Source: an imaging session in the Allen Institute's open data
# A motor cortex neuron that dims when its neighbours work, put in charge of the water

For forty minutes, one neuron in the motor cortex of a thirsty mouse controlled a water spout. The brighter the cell's calcium signal, the faster the spout slid towards the mouth. The spout arrived on 166 of 169 trials, although it was made almost five times less responsive along the way. On the scoreboard, this is a brain mastering a new skill.

The cells tell a different story. The chosen neuron was a slow, continuously glowing cell that usually dimmed when the surrounding network surged. It was dimmer during trials than between them, and it moved the spout mainly because its resting glow already exceeded the threshold. Meanwhile its neighbours were occupied with licking. One group of them answered the tongue as strongly at the end of the session as at the start, while a second group's response to drinking grew briefer.

## The circuit and the task

The upper layers of motor cortex combine sensory input with signals about the animal's own actions and pass the result to the deeper output layers. Their excitatory cells tend to fire in sparse bursts. Mixed among them are inhibitory cells, many of which fire more continuously, and some of which inhibit each other. A single-neuron brain-computer interface asks whether this network can find one arbitrary member, the conditioned neuron, and drive it on demand.

Often it can. In a 2026 bioRxiv preprint on this kind of task, Daie and colleagues report that conditioned neurons roughly doubled their activity within 40 trials, that few other cells changed as much, and that brief bursts produced most of the spout's movement in the last second before reward.

Here a two-photon microscope imaged one shallow plane of primary motor cortex, 122 micrometres deep, 38 times a second. The mouse was a female of nearly nine months from the Ai230 line, which carries the calcium indicator XCaMP-G. The records do not say which classes of neuron were labelled or how much training came before. The population described below is 726 cells, most of them only weakly active. Responses are given as a percentage of a cell's average brightness, with the effect of focus shifts removed unless stated.

Each trial began with a tone and the spout 7 mm from its goal. The neuron had ten seconds to bring it in. A lick within the next two seconds released a drop of water, as happened on 142 trials. After a three-second pause, the spout withdrew for the next trial as soon as the neuron's signal briefly fell low. The gain, meaning the spout speed earned per unit of brightness, was cut eight times, 4.8-fold in all.

## 1. The conditioned neuron falls when the network rises

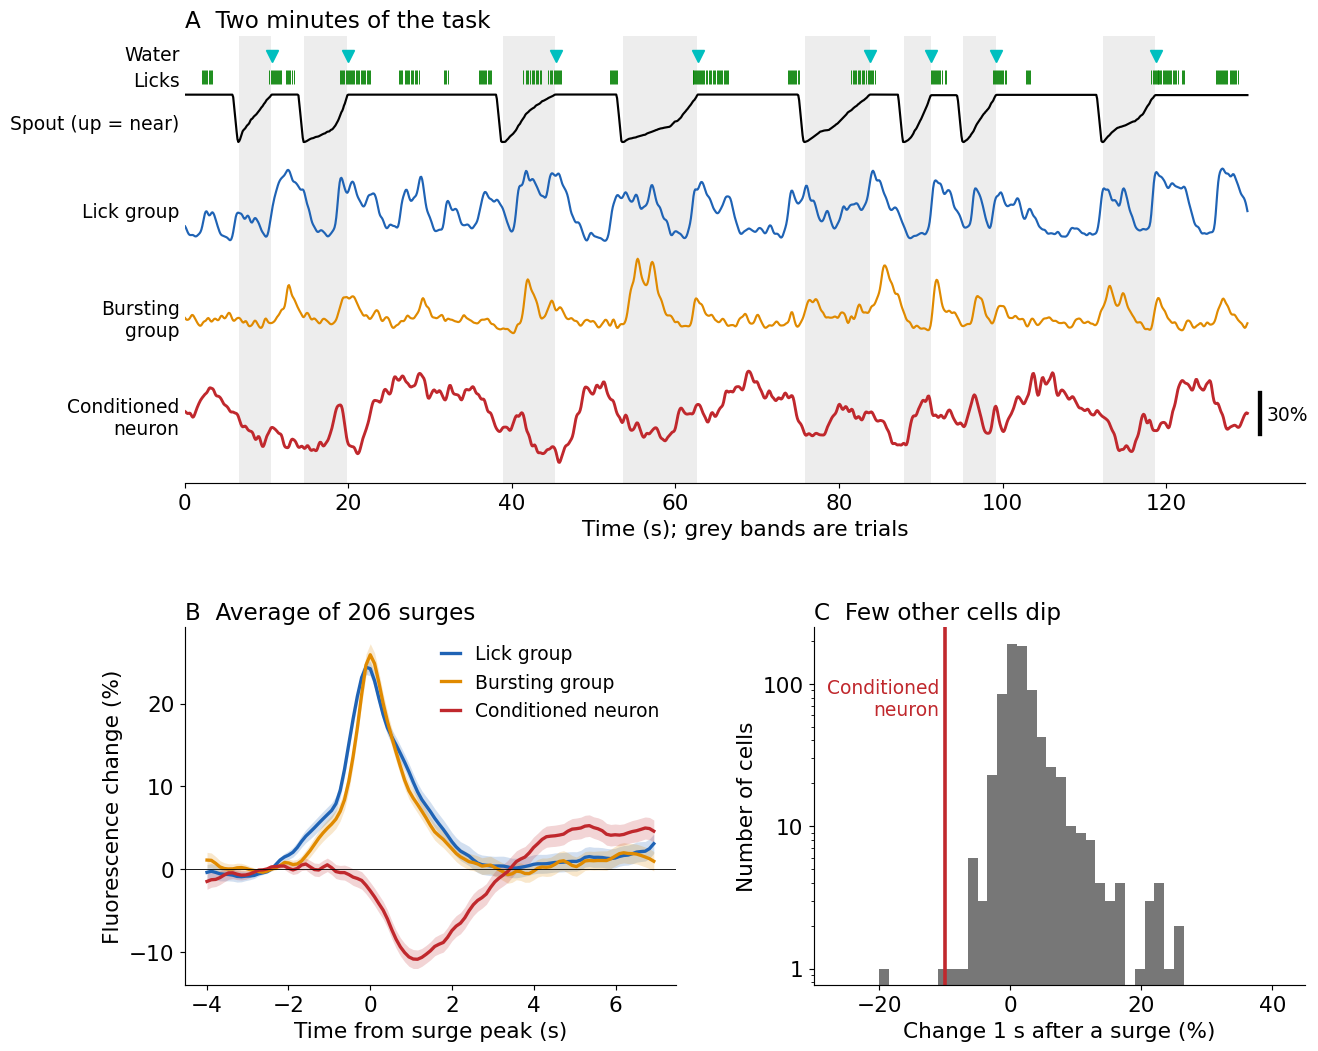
Most pairs of cells had little in common. Among the 228 cells with the clearest signals, the median correlation was 0.04. Two groups stood out, with correlations of about 0.35 inside each and 0.21 between them. A lick group of 30 cells rose and fell in broad waves around bouts of licking. A bursting group of 25 cells stayed quiet for longer and then flared. Together they produced 206 surges, typically about nine seconds apart.

The conditioned neuron did the opposite, dipping after three surges in four (panels A and B). It fell by 10% on average, reached its low point one second after the network's peak, and recovered by about 3.5 seconds. At that one-second delay its correlation with the two groups was −0.48, and it was similar in both halves of the session. Traces shifted out of register never went beyond −0.10.

The two groups predicted 24% of the neuron's variance in held-out stretches of the recording, whereas recent licks and water predicted 4%. It also dipped by 14% after the 33 surges with no spout contact nearby. Nearly all of those came while the spout was out of reach, however, so the tongue may still have been at work.

This behaviour was rare (panel C). One second after a surge, roughly 100 cells were still elevated by about 5% or more, and only about a dozen were as far depressed. Just one dipped clearly further than the conditioned neuron. The cell was unusual in other ways too. It was the brightest of 30 sites monitored live, and its fluctuations persisted for 2.2 seconds, against about one second for the typical active cell.

Tissue movement does not remove the effect: discounting every measurable trace of it left a correlation of −0.35. A shadow from a dilating blood vessel would have similar timing but is unlikely, since nine structures judged to lie next to the cell changed by between −1% and +15% over the same interval. The relation was weaker, however, in the middle of the pauses between trials (−0.24). In two brief recordings at rest, the cell opposed the network in one and flared along with it in the other.

A plausible mechanism is a steady discharge that is interrupted by inhibition when the network becomes active, with slow clearance of calcium adding to the delay. A known circuit could do this. Inhibitory cells that express the peptide VIP suppress those that express somatostatin, and in visual cortex the VIP cells are active when the mouse runs (Millman and colleagues, eLife, 2020). The conditioned neuron could be an inhibitory cell on the receiving end of such a circuit. That is a guess from its dynamics alone, and a common input that excites the groups while withdrawing drive from this cell would look the same.

## 2. The population follows the act of licking, with or without water

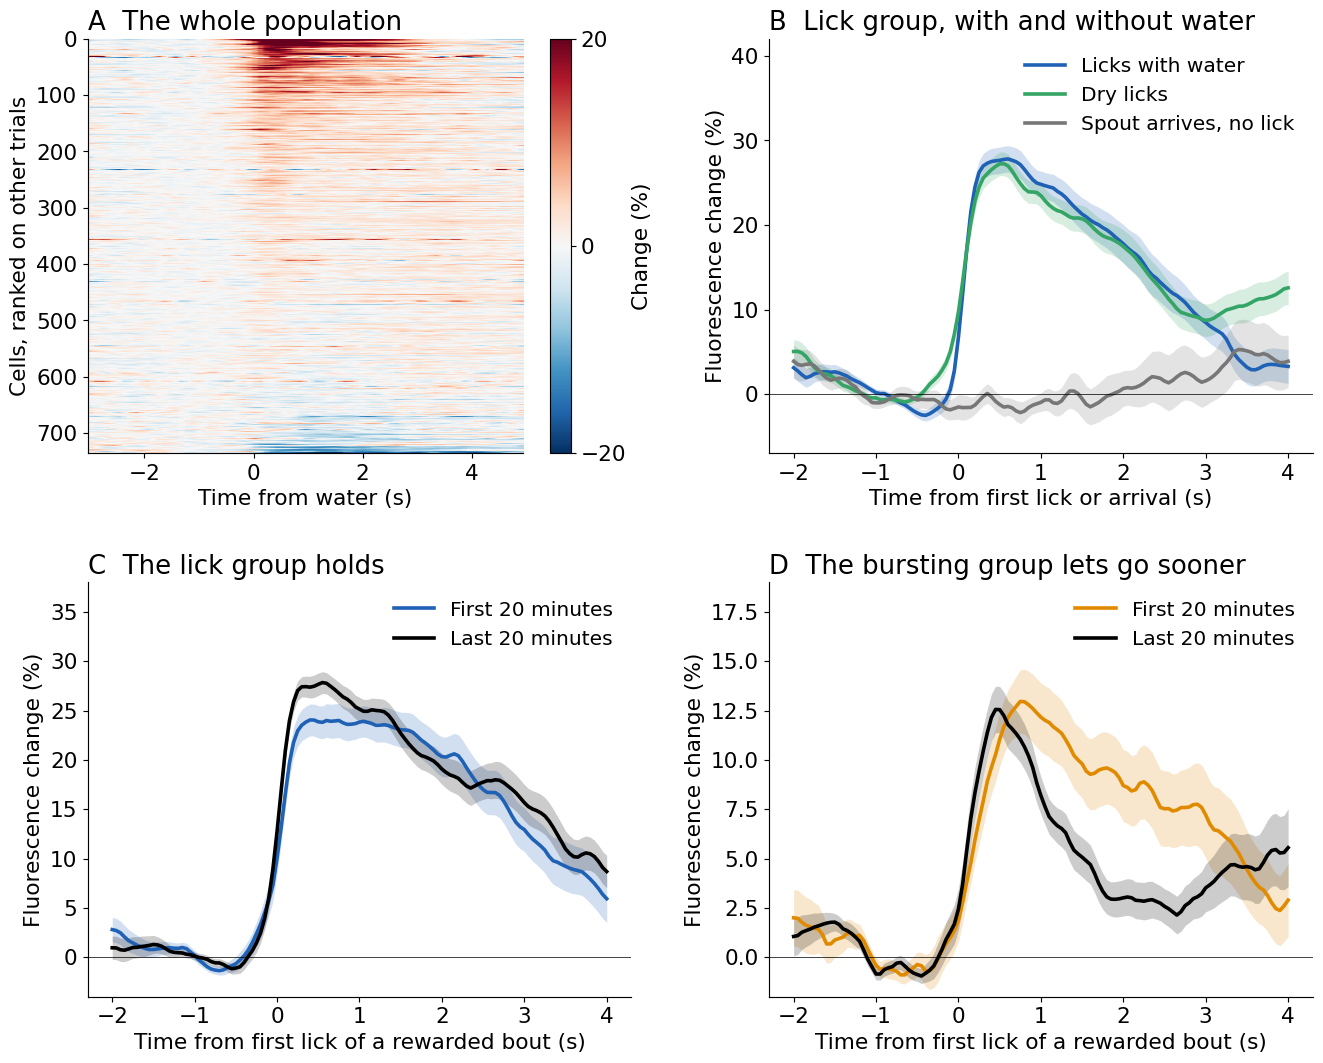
Drinking recruited the field broadly but unevenly (panel A). In the 1.5 seconds after water, 309 cells (43%) brightened and 29 (4%) dimmed. Most changes were small, with a median rise of 4.5%, and discounting all light from surrounding axons and dendrites shifts the balance to 37% and about 11%. Only 55 cells (8%) rose by more than 10%. The suppressed cells fell by a median of 6%. The pattern was highly repeatable, with a correlation of 0.92 across cells between alternate trials.

The mouse's own habits separated the action from its outcome. Between trials it often licked the empty spout, and on 17 trials it let the spout arrive without licking. In 53 pairs of bouts matched for length and time in the session, the lick group rose by 25% with water and 23% without (panel B). When the spout arrived and the mouse ignored it, the group did not rise at all (−1%, standard error 1%). Of the 55 strong responders, 46 also responded to dry licking, and the population patterns for wet and dry bouts correlated at 0.83.

The bursting group also made little distinction, rising by 10% in wet bouts and 8.5% in dry ones. The lick group did start from a higher level before rewarded bouts, as the spout approached, and so reached a higher absolute peak.

The lick group was fast to start and slow to stop. In bouts that began as the spout arrived, it reached half its peak about 0.07 seconds after the first tongue contact, ahead of the bursting group at 0.22 seconds. It stayed above half its peak for 2.3 seconds, although these bouts typically lasted 0.9 seconds; slow calcium clearance probably supplies part of that tail. Because calcium lags firing, the cells could carry a movement command, a copy of it, or feedback from the mouth. They may equally reflect a posture or a jolt of arousal that accompanies licking. Six of the 15 cells that were brightest relative to their surroundings belonged to this small group, which hints that it includes continuously firing cells.

## 3. One group holds its response while the other lets go sooner

The mouse's interest waned. Between the first and last ten minutes, licking fell from 1.5 to 0.6 contacts per second, and bouts at the empty spout fell from 47 to 11. The mouse ignored the arriving spout on 1 of 122 trials in the first half hour and on 16 of the 47 that followed. Seven other rewards, all in the first twenty minutes, were lost because it licked during the approach and stopped too soon.

The lick group was indifferent to this (panel C of the same figure). Its response after water was 19% in the first twenty minutes and 18% in the second. The bursting group's fell from about 10% to 4%, but these cells had not dropped out (panel D). In the first second of a rewarded bout they rose by 10% in both halves of the session. What faded was the following two seconds, from 9% to 4% (p = 0.004). Their response to dry licking did not decline (6%, then 10%), and the overall size of their fluctuations barely changed.

So both groups kept marking the start of a bout, but only one sustained its response as before. The bursting group may follow the vigour of the act, or body movements that an eager mouse adds and a sated mouse omits. Rewarded bouts did shorten, from 1.6 to 1.0 seconds, although the number of licks did not account for the change. Satiety, fatigue and habituation cannot be told apart here. The bursting group is also the less sharply defined: half of the recording was enough to recover 25 of the 30 lick cells as a group, but as few as 16 of the 25 bursting cells.

## 4. The neuron delivered the spout without responding to the trial

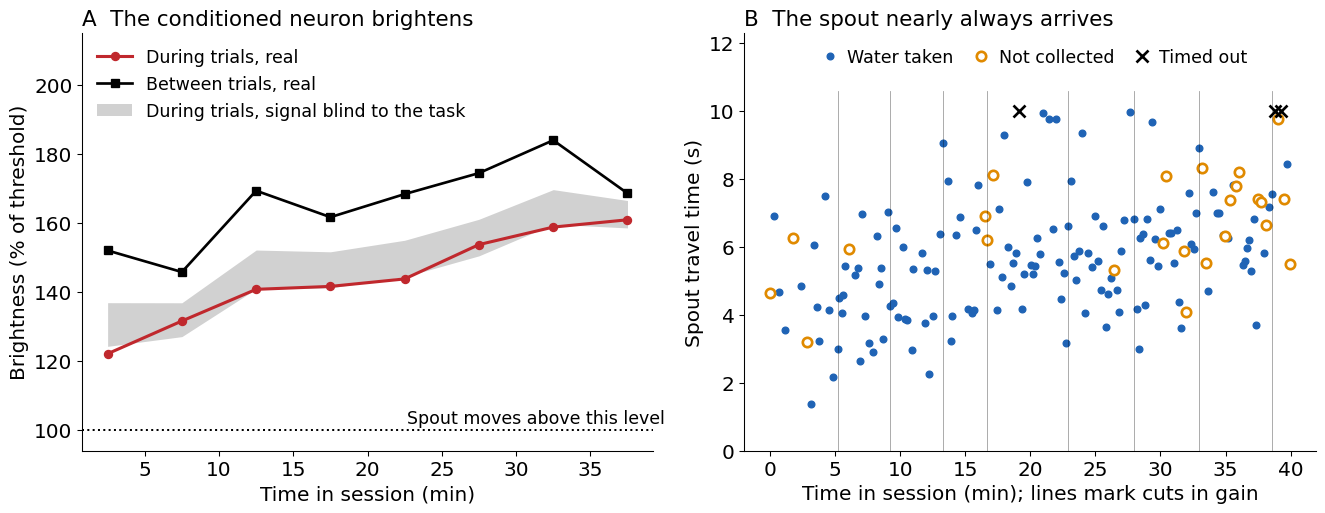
The conditioned neuron was above the threshold for spout movement 96% of the time. Even at rest, before the task, it had been above that level more than 80% of the time. The spout therefore crept in steadily, covering the first 4 mm in a median of 3.4 seconds and the last 3 mm in 2.2 seconds. A signal with no fluctuations at all, following only the cell's minute-by-minute average, would have completed every trial, in a median of 4.7 seconds. The real cell took 5.8.

The neuron was dimmer during trials than between them throughout the session (panel A). Much of that gap is built in, because a trial could start only when the cell was low. The fair question is whether it then rose more than its own recent history predicted. It did not. Over the five seconds after the tone, its uncorrected signal ran 4.5% below that prediction (standard error 0.7%). The shortfall shrank to 2.8% with focus removed, and to zero when the spout-linked artefacts described below were discounted too. The cell was brightest about six seconds after water, when its activity could only postpone the next trial.

One number does look like learning. The neuron's brightness during trials rose by 25% from the first ten minutes to the last. Yet artificial signals that shared its slow trend and its style of fluctuation, but were blind to the task, rose by the same 25% under the same rules (95% range 21 to 30%). They also brought the spout in on 97% of trials.

Two things produce this rise. The cell's baseline climbed, by 19% between trials. And each cut in gain also relaxed the requirement for starting a trial, so that later trials could begin with the cell already brighter. The median wait for the cell to fall low shrank from 11 seconds at the first setting to under half a second in the last twelve minutes. The climb did not fully offset the cuts in gain, and travel time lengthened from 4.5 to 6.6 seconds (panel B).

There was thus little for the circuit to learn from. Only three trials timed out, so almost any activity brought the spout in. The cell's wiring may have added a further obstacle: if effort in this network takes the form of a surge, then trying harder would slow the spout.

## 5. The neuron's slow brightening mattered, but was not special

The rising baseline had real consequences. Without it, the same fluctuations at the same gains would have completed only about two thirds of the last 59 trials, against the actual 97%.

It could be a form of learning, a sustained increase in firing that needs no timing. The neuron brightened by 18% overall, more than the 8% of the median cell. Its shortfall after the tone also narrowed by a few percentage points, as learning would predict, but this trend was within the noise.

Against that reading, the background tissue brightened by 8% as well, and 21% of the other cells brightened more than the conditioned neuron without being rewarded for it. Another 14% dimmed by more than 15%, so large slow changes were common. The rise also continued as the mouse lost interest in the water. A calmer network could have released the cell, although surges became rarer only in the last ten minutes, after most of the rise. Slow drift in the tissue or optics is the simpler explanation, but this session cannot exclude sustained learning.

## 6. The neuron's ramp before reward was mostly a shift in focus

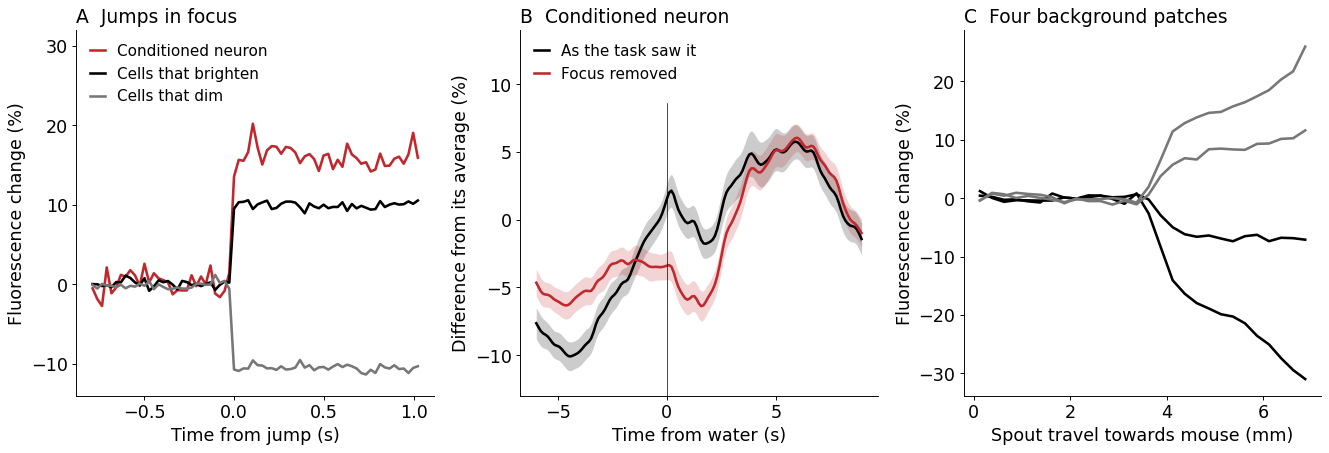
One of the two strongest patterns shared across the field was not neural. On 165 occasions, about half the cells brightened and the other half dimmed within roughly 50 milliseconds, then held their new level (panel A shows the more sensitive cells). Quiet cells were affected as much as bursting ones. Two thirds of the shorter intervals between these jumps lay close to multiples of 1.58 seconds, where chance would give a fifth. Such clockwork points to automatic refocusing by the microscope, which would bring some cells further into the imaged plane and push others out.

The conditioned neuron was especially exposed. It rose or fell by 17% at a typical jump, against 5% for the median cell, presumably because the plane cut it near one edge. Focus, including slower shifts between jumps, accounted for 26% of its variance, frame-to-frame noise aside.

As the task saw it, the neuron ramped up by 8% over the three seconds before water, much as a trained cell should (panel B). With focus removed, the ramp was only 2 to 3%. Movement in depth is known to distort the apparent relation between neural activity and behaviour (Ryan and colleagues, Journal of Physiology, 2020). In a closed loop it does more, because the distorted signal helps decide when the reward comes.

## 7. Few cells tracked the spout

A circuit that controls a spout might be expected to represent where it is. Four small patches of background tissue seemed to do so with great precision (panel C). They were flat for the first 3.5 mm of travel, after which two brightened and two dimmed, by up to 30%. They switched at the same place on fast and slow trials, with or without licking.

Their timing gives them away. As the spout withdrew, the brightening and dimming patches changed together and had essentially finished as it passed that same point. Calcium signals lag their cause and fall more slowly than they rise. The focus shifted at the same moment, by enough to dim the conditioned neuron by about 3%. The likeliest explanation is that the spout assembly touched the animal or its holder midway and displaced the tissue slightly. If so, the approaching spout gave a small mechanical boost to the very signal that moved it.

Among cell bodies, only about ten of 726 followed the spout reliably on both approach and withdrawal, most by less than 10%. One was convincing. It brightened by 19% while the spout was away and rose about 0.3 seconds behind the mechanical signal, as a neuron should. It may signal waiting, a movement made while waiting, or the loss of touch: in the Daie study, a pole on the spout lets the whiskers feel its approach.

## What this session adds

This is one plane in one mouse on one day, with no measure of forelimb, whisker or pupil movement. Within those limits, it shows a superficial motor circuit organised around the animal's own bouts of action. A stable group of cells marks each bout, a second group joins drinking more briefly as the session wears on, and a few cells tend to fall when the others rise.

The interface happened to be connected to one of those few. Whether cortex can learn to drive such a cell on cue remains open, because this task never required it. If the inhibitory explanation is right, a higher threshold might teach the mouse to keep still and let the network fall quiet.

